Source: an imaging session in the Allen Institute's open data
# A motor cortex that pulses, and stops pulsing to drink

This patch of mouse motor cortex had a pulse. For much of the time, about every second and a half, the tissue brightened by a quarter within a tenth of a second and then faded. The pulse ran while the mouse rested and carried on while it was supposed to be earning water with a single neuron. It ignored the tone that opened each trial. But it never came in the first moments of drinking.

The session was meant to show a neuron learning, and that neuron showed no sign of it. The recording shows instead how a slow, collective rhythm relates to the firing of individual cells, and how such a rhythm can leak into a device that is supposed to listen to only one of them. All measurements come from one session in one mouse.

## The circuit and the task

Layer 2/3 of primary motor cortex is a sheet of interconnected excitatory neurons, held in check by local inhibitory cells. It combines input from the thalamus and other cortical areas and passes the result to the deeper layers that command movement. Its cell bodies sit in neuropil, a dense felt of axons and dendrites belonging to many other neurons.

In this five-month-old male mouse, excitatory neurons made the calcium indicator GCaMP6s, which brightens when a cell fires. A two-photon microscope followed 27 hand-picked cells, 125 micrometres deep, about 19 times a second. It recorded nearly four minutes of rest and then 18 minutes of task.

The outline drawn around each cell collects light from both the cell body and the neuropil. Here the "shared signal" is the brightening common to the outlines. A "transient" is a cell's own abrupt rise above that shared signal, by at least 60% of its baseline brightness, and probably marks a burst of spikes. The median cell produced 2.2 transients a minute.

One neuron, the conditioned cell, controlled a motorised water spout. After a tone, brightness above a threshold stepped the spout toward the mouth, with a delay of about 0.35 seconds. Nine steps within ten seconds brought it into the reward position, where a lick released water. The next trial waited for the cell to be quiet for half a second. The mouse succeeded on 24 of 74 completed trials.

The rig also scheduled one to four seconds of blue light after every trial, and the mouse had received a virus that the records do not name, perhaps to make some cells sensitive to light. No flash appears in the traces, and whether the light reached the brain is unknown.

## The tissue beats about two-thirds of a time per second

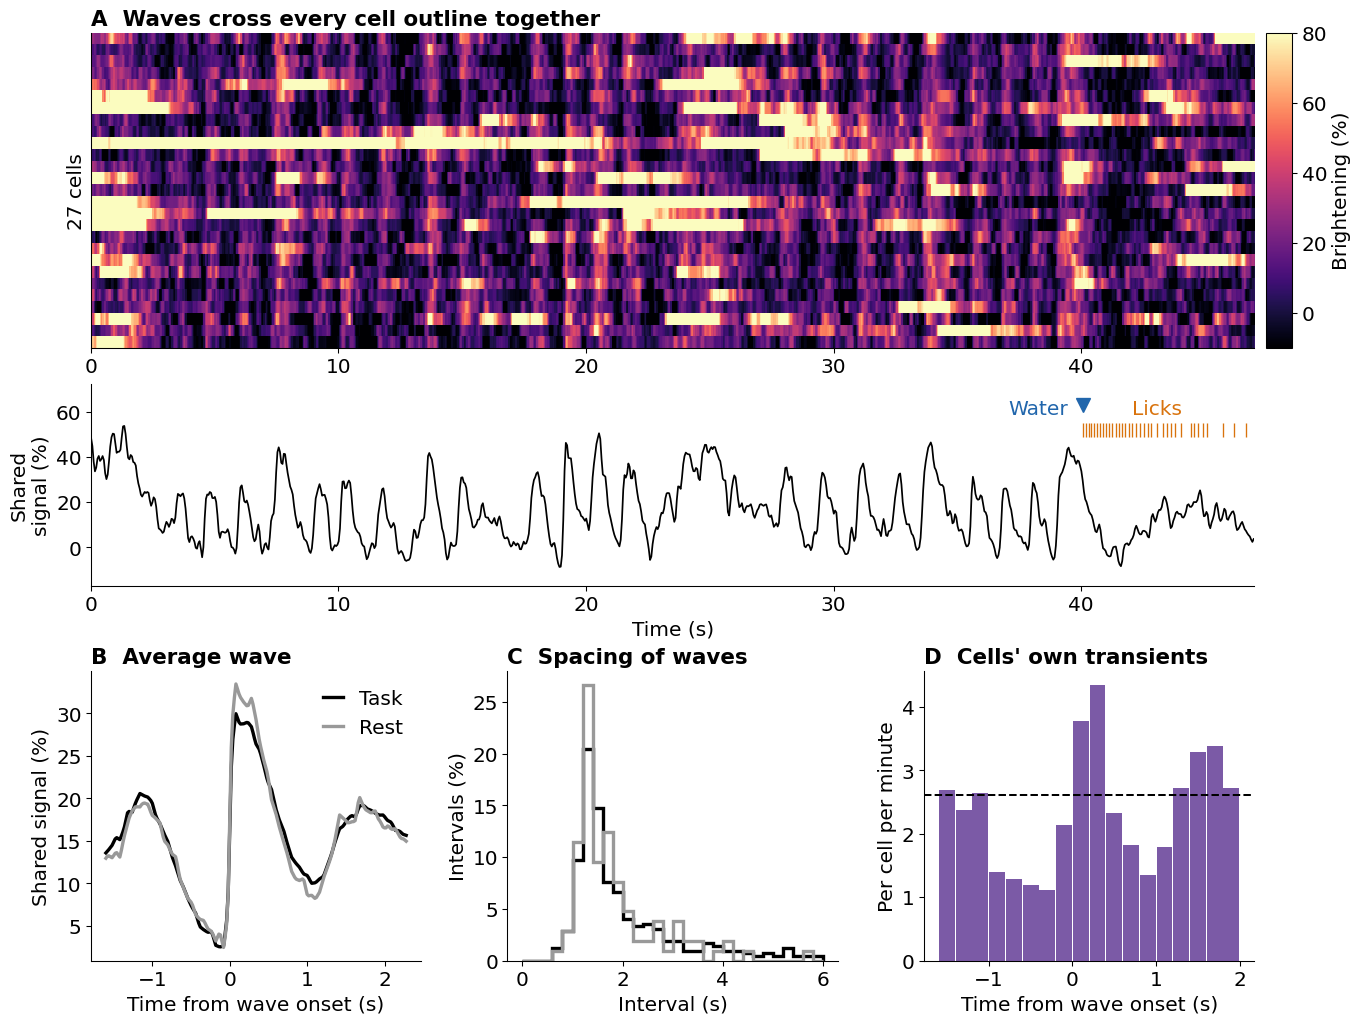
In the top panel, the thin vertical stripes are waves and the bright horizontal streaks are single cells firing. The task contained 421 waves, or 24 a minute, and rest contained 28 a minute. Their shape was nearly the same in both. The shared signal climbed by about 25% of baseline in roughly 0.1 seconds and stayed above half height for 0.7 seconds.

Waves came in trains, with a rhythm near 0.65 Hz. The commonest spacing was about 1.3 seconds, the median was 1.6, and only 4% of intervals were shorter than a second. Trains, meaning runs of waves less than 2.2 seconds apart, filled 38% of the task and 54% of rest. The longest in the task lasted 21 seconds.

All 27 outlines brightened with the average wave, by 13 to 31%. Two separate halves of the sample gave nearly the same rhythm, with a correlation of 0.89. Movement of the brain is an unlikely source, because a shift should brighten some outlines and dim others. Sideways displacement stayed within about two micrometres, and brain position barely followed individual waves, with correlations of 0.12 or less, although it was sampled only about once a second.

The sharp rise and the enforced gap suggest a network that ignites together, shuts down, and needs about a second to recover. Recurrent excitation followed by inhibition or adaptation would behave this way. A rhythmic drive from the thalamus could too.

Whether this is healthy activity is an open question. Slow synchronised fluctuations are normal in the cortex of a still, awake mouse and weaken when it moves its whiskers, though they are usually measured at a faster 1 to 5 Hz (Pala and Petersen, 2018, eLife). But some mouse lines related to this one produce epileptiform events, brief discharges like those seen between seizures. These recur at 0.1 to 0.5 per second, with a dead time of 0.5 to 1 second. They are strongest in somatosensory, motor and frontal cortex and can appear mainly in neuropil, although in the two lines nearest this one only two of nine mice had them (Steinmetz and colleagues, 2017, eNeuro). The waves here, at 0.4 per second overall, match them in rate and spacing. Only an electrical recording could decide.

## Cell bodies follow the waves but fire more without them

A wave is not a burst in every neuron. The average wave coincided with less than one transient among the 27 cells. About half of the waves had none, and those waves were just as large as the rest. The wave is therefore probably carried by neuropil, or by firing too slight to stand out in any one cell body.

The cells did feel it. Transients were 1.6 times as frequent as chance in the first 0.4 seconds of a wave, and less than half as frequent as chance in the trough before it (panel D above). This is further evidence that the waves are neural.

Over longer stretches the relation reversed. Cells averaged 1.8 transients a minute during wave trains and 3.1 between them, and 21 of the 27 were less active during trains. The ratio was about the same at rest, and when separate sets of cells supplied the waves and the transients.

The conditioned cell followed this rule. Only 10 of its 48 transients fell within trains, against 18 expected. Even well away from rewards, the rhythm had already thinned one to five seconds before the cell fired, to 1.2 waves against 1.9 at comparable moments. The link was too loose to forecast success: the four seconds before the tone held a similar number of waves on rewarded and missed trials, 1.4 and 1.6.

The brain was also stiller during trains. It shifted by 0.24 micrometres from one second to the next, against 0.39 between trains, and the strength of the rhythm tracked its position, with a correlation near 0.35 both at rest and in the task. A likely reading is that the trains are the idling state of a motionless mouse. Each wave opens a brief window for firing, but bursts come more readily when the animal stirs. Movement or arousal could both end the trains and drive the cells.

## The same cells fire together at rest and in the task

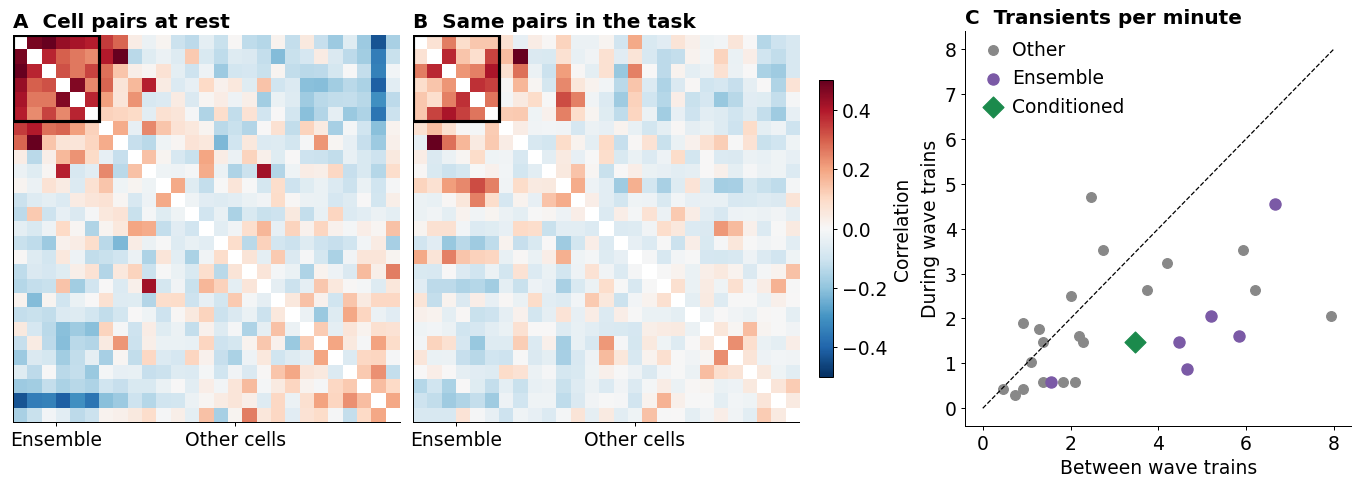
With the shared signal removed, most pairs of cells were close to independent. But six cells that moved together strongly at rest, called the ensemble here, had an average pairwise correlation of 0.37. The same six, chosen from rest alone, correlated at 0.23 during the task, while pairs among the other cells averaged about zero. The group has soft edges: an equally good choice of sixth member gives 0.15 in the task.

Across all 351 pairs, the pattern of correlations at rest matched that in the task at 0.55. Shuffling the cells' identities rarely gave more than 0.13, and the two halves of the task matched each other only a little better, at 0.62. Cells that were busy at rest also stayed busy in the task, with a rank correlation of 0.76. The task largely reused the activity patterns already present.

The ensemble avoided the rhythm especially strongly, falling from 4.7 transients per cell per minute between trains to 1.9 during them (panel C). The conditioned cell was not a member, and its correlation with the six was −0.04.

Shared input or mutual connections could bind these six cells. One guess is that they accompany a recurring movement, such as a shift of the forelimbs. Their activity was weakly related to brain motion, with a correlation of at most 0.17, but no measure of limb movement was available.

## During drinking the waves halt and the cells fall quiet

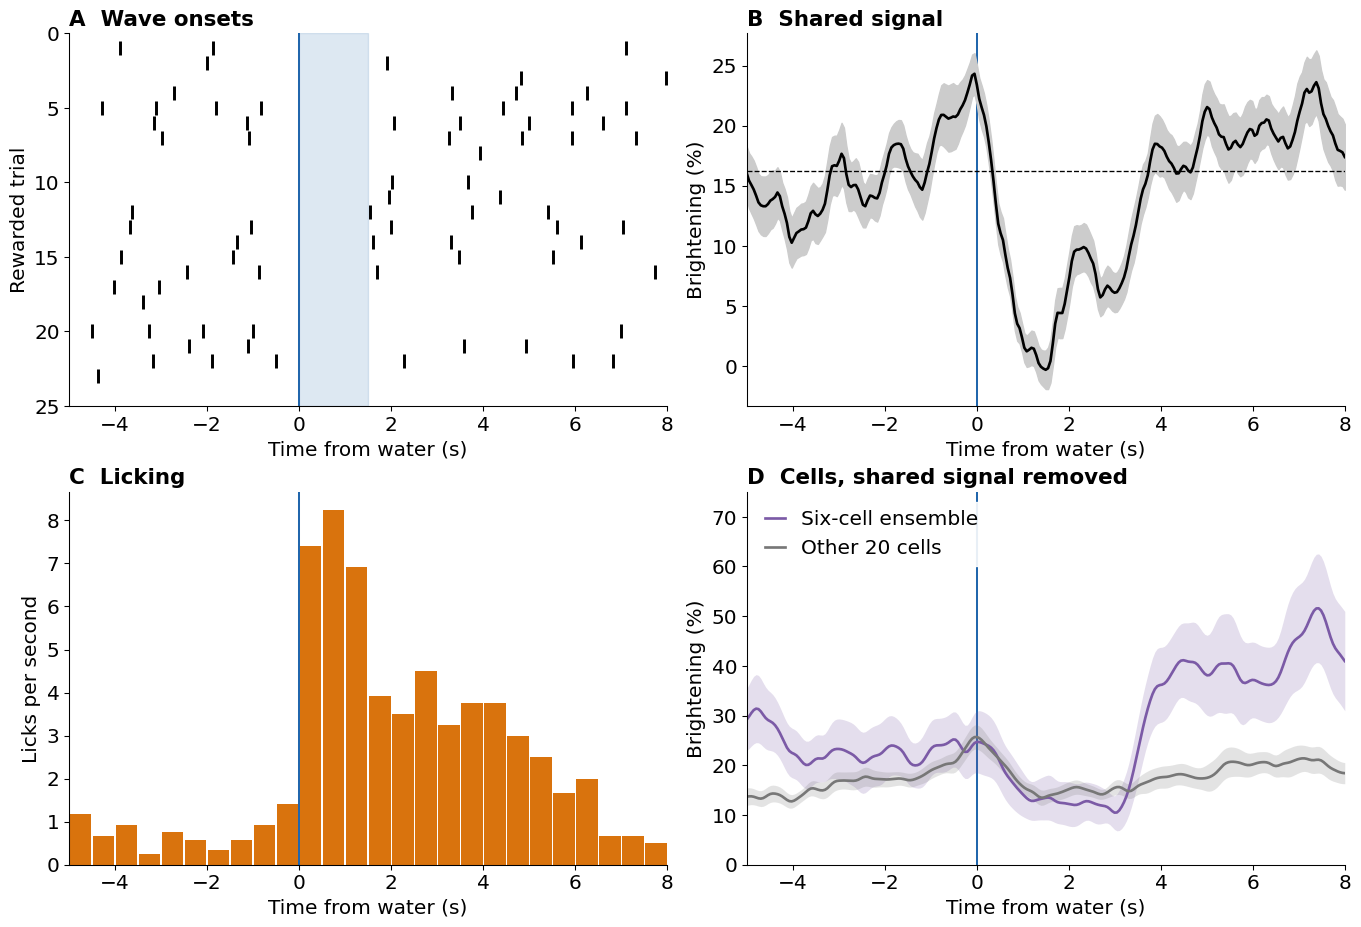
In the 1.5 seconds after water arrived, no wave began on any of the 24 rewarded trials. Randomly timed windows would have held 14 in total, with a 95% range of 9 to 20. The first wave returned after a median of 3.5 seconds. The tone did nothing comparable. The two seconds after it held 57 waves against 58 expected.

Water did not always have a rhythm to interrupt. A train was under way at only 8 of the 24 rewards, and the last second before water held 3 waves against 10 expected, perhaps partly because the conditioned cell favoured wave-free stretches. That preference does not explain the pause after water. Equivalent windows after 24 of the cell's unrewarded bursts held 12 waves.

The cortex did not replace its rhythm with steady high activity. While the tongue worked at seven or eight licks a second, the shared signal sank from its session average of 16% above baseline to 2%, about the level of a trough between waves. It was below average after every reward. Sixteen of the 27 outlines dimmed significantly and none brightened.

Much of that dimming was background, to which unmeasured changes in blood flow could contribute, and no single cell's suppression was statistically secure once the shared signal was removed. Pooled together, though, the cell bodies clearly fell quiet. In the first two seconds or so of drinking, the 26 unconditioned cells produced 22 transients against 54 expected. The ensemble was hit hardest, with 4 against 17. It then rebounded after about half of the rewards, for a total of 67 transients against 43 expected between three and eight seconds (panel D).

Blue light cannot have started the pause, since it was scheduled more than two seconds after the water, but it overlapped the start of the rebound. The same light after missed trials brought no ensemble rebound and no clear change in wave rate. It did coincide with a dip in the shared signal of five percentage points, which could equally reflect the trial ending.

Licking alone may not be enough either. Ten bouts of unrewarded licking left the shared signal at its average level and held 3 waves against about 6 expected. Those bouts were few and less than half as vigorous, so reward and intense licking cannot be separated.

One guess is that two processes are at work. Arousal as the spout arrives could break up the rhythm. Then, during drinking, this patch may lose its drive or be inhibited while mouth-related cortex takes over. In that mouth-related region, most pyramidal neurons that respond to licking increase their firing, and only 15% are suppressed (Giordano and colleagues, 2023, Journal of Neuroscience). The quiet here would fit a patch concerned with some other part of the body.

## A few outlines reveal drinking, mostly through their background

Because the dimming is so widespread, almost any outline carries news of it. On held-out stretches of the session, one second of signal from a typical single outline separated drinking from other moments with a score of 0.74, where 0.5 is chance and 1 is perfect. Five outlines reached 0.86, and all 26 unconditioned ones reached 0.91.

The cells' own activity told much less. With the shared signal removed, one cell scored 0.53 and five scored 0.61, no better than the upper range of chance. All 26 together reached about 0.7, ranging from 0.6 to 0.8 with the way the background is removed.

Sparse firing probably explains the gap. A neuron that bursts twice a minute is silent in most seconds anyway, so its silence says little. Neuropil pools many neurons and would report a general lull at once. One outline with its background was about as informative as 26 cell bodies without it.

## Noise moved the spout, in time with the waves

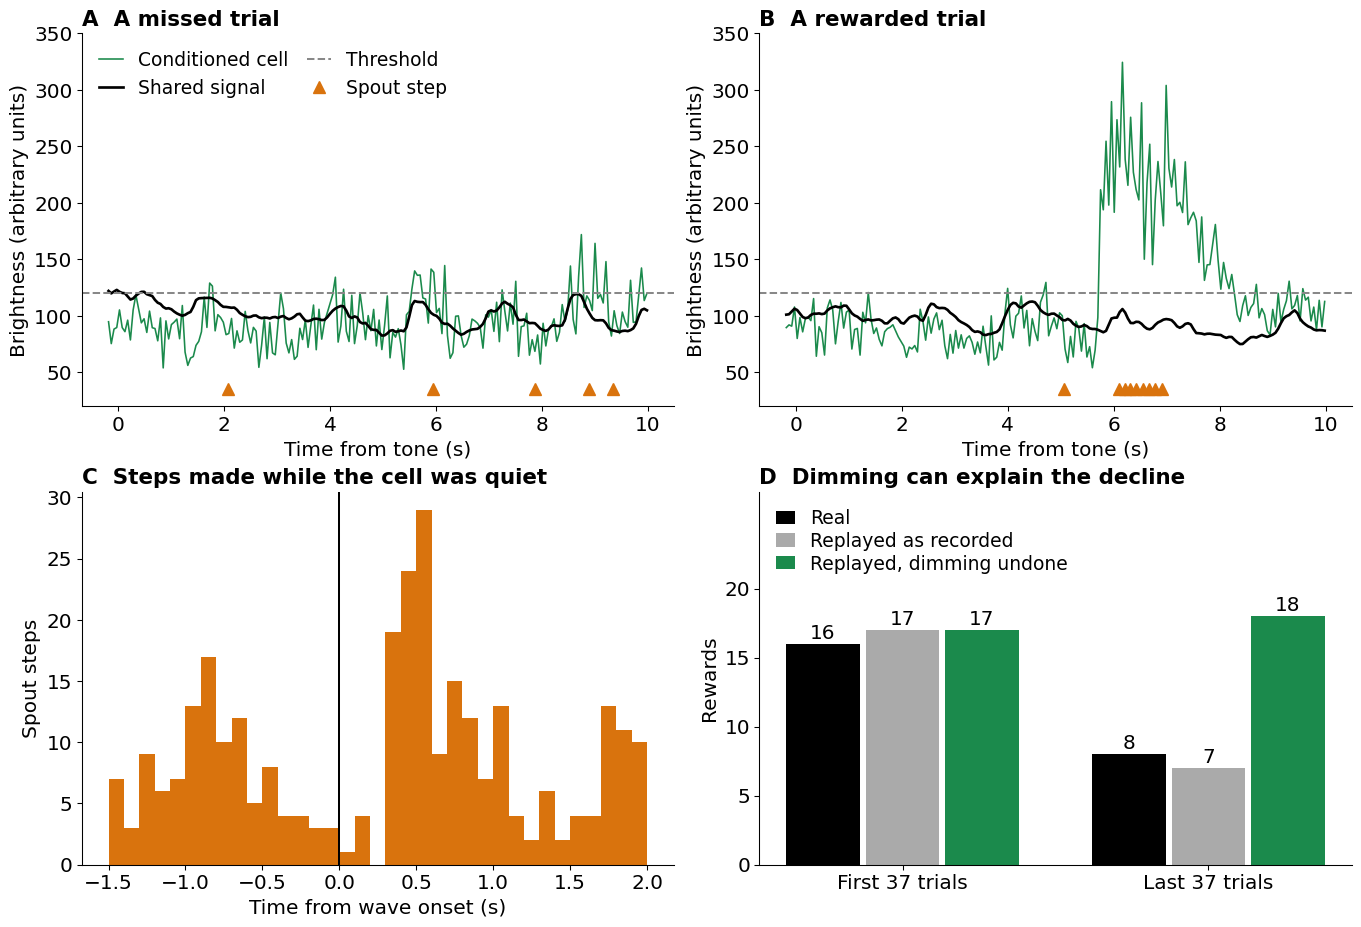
The conditioned cell really did earn the water. It showed a clear rise of its own on all 24 rewarded trials and on only 9 of the 50 misses. Replaying its recorded brightness through the spout's control rule reproduced the outcome of 72 of the 74 trials. With its transients removed, the replay earned only 3 rewards.

Yet 186 of the 415 steps taken during trials, or 45%, came while the cell showed no clear rise of its own. The share is a third if fainter rises are credited to the cell. The background sat about a quarter below threshold, close enough for measurement noise to cross, most easily on the crest of a wave (panel A). These steps therefore kept time with the rhythm. Their rate jumped from 0.07 per second just after a wave began, when the delayed spout was still answering the trough, to about 1 per second at 0.3 to 0.6 seconds (panel C). Missed trials averaged four of the nine steps required.

The waves set the timing of these steps far more than their number. Flattening the shared signal to its average in the replay left about 85% of them and still gave 24 rewards. But the spout is the animal's only continuous report on the chosen neuron, and a third to a half of its steps said little about that neuron. One guess is that such feedback makes the right neuron harder to find.

## The conditioned cell showed no learning, and dimmed as rewards fell

In other mice on this task, the conditioned cell on average roughly doubles its activity within 40 trials and success rises with it (Daie and colleagues, 2026, bioRxiv preprint). This cell produced 2.7 transients a minute at rest and 2.7 a minute in the task, with 26 in the first half and 22 in the second. Its average activity was, if anything, higher during the short rest period.

Nor did it aim its firing. Half of its transients began while the spout could respond, which was 58% of the time. Five of its six largest began outside that window. When its activity was slid in time against the trials, the replay earned 28 rewards on average, with a 95% range of 23 to 33. The real 24 needed no regard for the tone.

Rewards fell from 16 in the first 37 trials to 8 in the last 37, a decline that is only suggestive statistically (p = 0.08). It looks like a mouse losing interest. But the mouse collected its water typically within 0.12 seconds, as promptly late as early. Waves were about as frequent in the two halves, at 24 and 23 a minute, although trains filled somewhat more of the later one.

The cell itself changed in two ways. Its very large bursts stopped: six of the eight biggest came in the first half, and none in the last six minutes. And its outline dimmed by 15% between the first and last five minutes, against 6% for the median cell, while the threshold was lowered by less than 3%. The background then supplied fewer free steps, and modest transients no longer sufficed. Undoing the dimming in the replay raised late rewards from 7 to between 13 and 18, depending on how it is undone, against an early count of 17 (panel D shows the most generous case). Dimming could therefore account for much of the decline. Bleaching or drift is its likely cause, and the tissue did slip by a micrometre or two late in the session, though a fall in steady low-level firing cannot be excluded.

## What this patch of cortex was doing

The circuit moved among three conditions. In wave trains, the background pulsed and cell bodies fired sparsely, in time with it. Between trains, cells burst more freely, some in a group that was much the same with or without a task. In the first seconds of drinking, waves and bursts both subsided. The conditioned cell, like its neighbours, preferred the stretches between trains, and 24 rewards did not make it fire more.

One session cannot say why no learning appeared. The noisy feedback, the fading baseline, a possibly abnormal rhythm and the undocumented light treatment are all candidates. It does show that, in this cortex, drinking the water went with a far larger change in the local network than the tone that announced a chance to earn it.

